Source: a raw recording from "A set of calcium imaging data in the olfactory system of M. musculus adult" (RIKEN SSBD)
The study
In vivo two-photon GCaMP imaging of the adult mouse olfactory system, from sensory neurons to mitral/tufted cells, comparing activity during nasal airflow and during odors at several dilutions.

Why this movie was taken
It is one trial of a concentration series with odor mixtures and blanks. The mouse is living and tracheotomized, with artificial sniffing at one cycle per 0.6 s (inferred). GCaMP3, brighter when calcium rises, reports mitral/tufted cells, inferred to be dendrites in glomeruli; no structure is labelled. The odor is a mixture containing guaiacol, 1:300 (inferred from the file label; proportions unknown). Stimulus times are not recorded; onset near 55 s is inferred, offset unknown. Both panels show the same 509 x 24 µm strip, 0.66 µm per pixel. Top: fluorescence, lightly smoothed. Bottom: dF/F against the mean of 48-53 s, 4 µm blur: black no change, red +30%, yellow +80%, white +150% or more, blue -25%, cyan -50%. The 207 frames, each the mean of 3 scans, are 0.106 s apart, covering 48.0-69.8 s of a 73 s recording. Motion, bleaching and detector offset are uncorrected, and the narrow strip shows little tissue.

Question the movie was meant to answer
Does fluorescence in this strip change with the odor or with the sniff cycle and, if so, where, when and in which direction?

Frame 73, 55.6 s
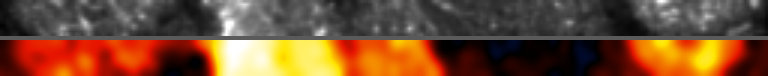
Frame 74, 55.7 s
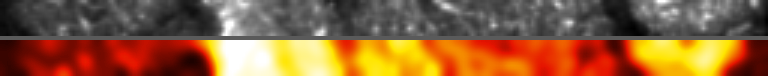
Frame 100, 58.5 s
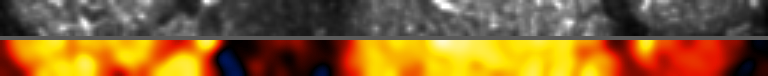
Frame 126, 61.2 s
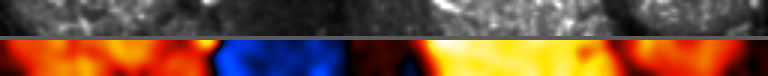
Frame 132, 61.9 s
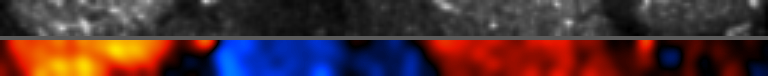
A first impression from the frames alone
Recruitment on the first odor sniff, not peak calcium, seems to predict which domains later fail. Seen: the 80 µm, 60 µm and beyond-gap domains rise at 55.3-55.4 s, and all later decline during the stimulus (collapse, stepwise failure, and crests shrinking from about +88% to +38%). The 115 µm domain and dim gap join only around 55.7-56.0 s and keep cycling strongly until about 61 s. The 115 µm domain reaches about +120% and survives, whereas the 60 µm domain fails after weaker crests near +73-80%. Output-dendrite calcium alone therefore does not rank collapse. Inference: early recruitment may mark higher receptor sensitivity, so failure may be set upstream in the sensory neurons. Caveats: only five domains, one trial, and part of the 60 µm first step also occurs in the blank.

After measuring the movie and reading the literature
Early-responding smell units tire at strong odor
In one mouse, two of six smell-processing units that answered on the first sniff shut down during strong odor but kept going during weak odor, so responding early is not by itself a sign of coming failure.

Early response does not by itself predict failure: across four odor trials, 4 of 11 first-sniff responses hold and 2 of 12 later ones fail. The tests that would settle cause, imaging of sensory axons and a dilution series of the acetophenone mixture, could not be run with the movies offered.

Seen in this trial: with 1:300 guaiacol mixture, three domains respond on the first sniff (55.20-55.37 s after blank subtraction) and all weaken, 80 µm from +126% to below baseline, 60 µm from +99% to +39%, beyond gap from +87% to +45%. The 115 µm domain, the dim gap and the left domain join later and keep 81-94% of their peak. The left domain's apparent first step is also in the blank and is not an odor response.

The dilution series is the strongest evidence. The 80 µm domain starts 0.07-0.10 s after the switch in 4 of 4 odor trials, holds at the two weaker dilutions (0.83, 0.72) and collapses at 1:300 and acetophenone 1:100. The 60 µm domain behaves likewise. That is 2 of 6 domains. The beyond-gap domain fades at every guaiacol dilution, and the dim gap and beyond gap fail in acetophenone although they join late.

Within trials, earlier onset does go with decline (rho 0.64, p=0.013), in the same direction in 4 of 4. First-sniff amplitude does as well (-0.73), and blank-subtracted peak nearly so (-0.61, p=0.017). Dropping the 60 µm domain leaves onset at p=0.125. The claim that latency, not peak, is the predictor is therefore not established.

The inference that early recruitment marks sensitivity fits guaiacol: the three early domains respond most at 1:8100. I favor sensitive glomeruli being overdriven by strong odor, then adapting or being silenced (60%). Cause and site are untested.

Could processing produce it? Averaging three scans (0.106 s) is finer than the 0.6 s sniff but blurs onset order within one sniff. The 4 µm blur mixes domain edges, chiefly the dim gap. Fixed-baseline dF/F with unsubtracted offset distorts comparisons of peak between domains, not late:peak ratios. The strip may cut glomeruli, and the excerpt ends before full recovery. Blank subtraction assumes similar baselines, yet the blank's gray baseline is displayed higher. None makes neighbors diverge at sharp borders; drift is below one pixel and the gray panel agrees.

Nearest opened paper: PMC8059884, whose Fig. 5E legend already says that the most sensitive glomerulus adapts more at high concentration. Left as new is a tentative first-sniff link in six domains of one mouse. The source paper was not available.

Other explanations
1. Chance or domain-specific habits among six re-used domains (about 27%). For: leaving out the 60 µm domain gives onset p=0.125; fate follows no single predictor in Acp. Against: same sign in 4 of 4 odor trials.
2. First-sniff timing or drive itself sets failure, apart from sensitivity (about 10%). For: onset p=0.013, first-sniff amplitude p=0.004. Against: 80 and 60 µm onsets barely change while fate reverses; 2 late joiners fail.
3. Artefact makes the collapse (under 3%). See the averaging and excerpting check in the full report.
Predictor question, separate from cause: peak calcium is not excluded. Blank-subtracted peak reaches -0.61, p=0.017, so the first reader's own refuting condition, peak doing about as well, is nearly met. Against peak: 115 µm (+122%) holds beside 80 µm (+126%), and 80 µm peaks higher (+135-143%) where it holds.
Site question: bulb inhibition (PMC11908152) against peripheral adaptation (PMC4585128); output dendrites alone cannot decide. Loss of sniff modulation as a marker of block: rho -0.54, p=0.044, but the 80 µm plateau is equally flat where it holds.

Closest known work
PMC8059884 (opened), nearest: glutamate input onto mitral/tufted cells. Same: adaptation strongest at the highest concentration, facilitation in other glomeruli, less inhalation coupling; its Fig. 5E legend says the most sensitive glomerulus adapts more at high concentration while others facilitate. Glutamate and calcium dynamics correlate (r=0.87-0.90). Left as new: only the link of first-sniff recruitment to later decline, and near-complete collapse with slow recovery; neither was in the passages read.
PMC11908152 (opened in passages): sensitivity of mitral/tufted glomeruli correlates with non-monotonic concentration response, explained by inhibition. Differs: it says the drop is a smaller response throughout, not rapid adaptation; here a full response collapses.
PMC4585128 (opened): glomerular habituation after 30 s of odor traced to sensory-neuron adaptation. Differs: decline relatively uniform across glomeruli regardless of initial intensity, at moderate concentration.
PMC12236928 (opened in passages): earliest glomeruli are consistent across concentrations. Differs: later responders are the suppressed ones.
PMC6666444 (not openable): title only, peripheral adaptation and high odor concentration.

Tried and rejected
Left domain as an early survivor: rejected, its step is in the blank. Pooled onset-ratio correlation: rho 0.23, p=0.28. Simple within-trial permutation (p=0.007 onset, 0.046 peak): set aside because the same six domains recur. Onset thresholds of 0.10-0.25 give the same sign (rho 0.61-0.66, p 0.012-0.036). My first draft rated peak as the weaker predictor; blank subtraction narrowed that gap. My first draft also gave the sensitivity account 75%; lowered because guaiacol sensitivity cannot explain acetophenone failures. Drift and clipping: excluded.

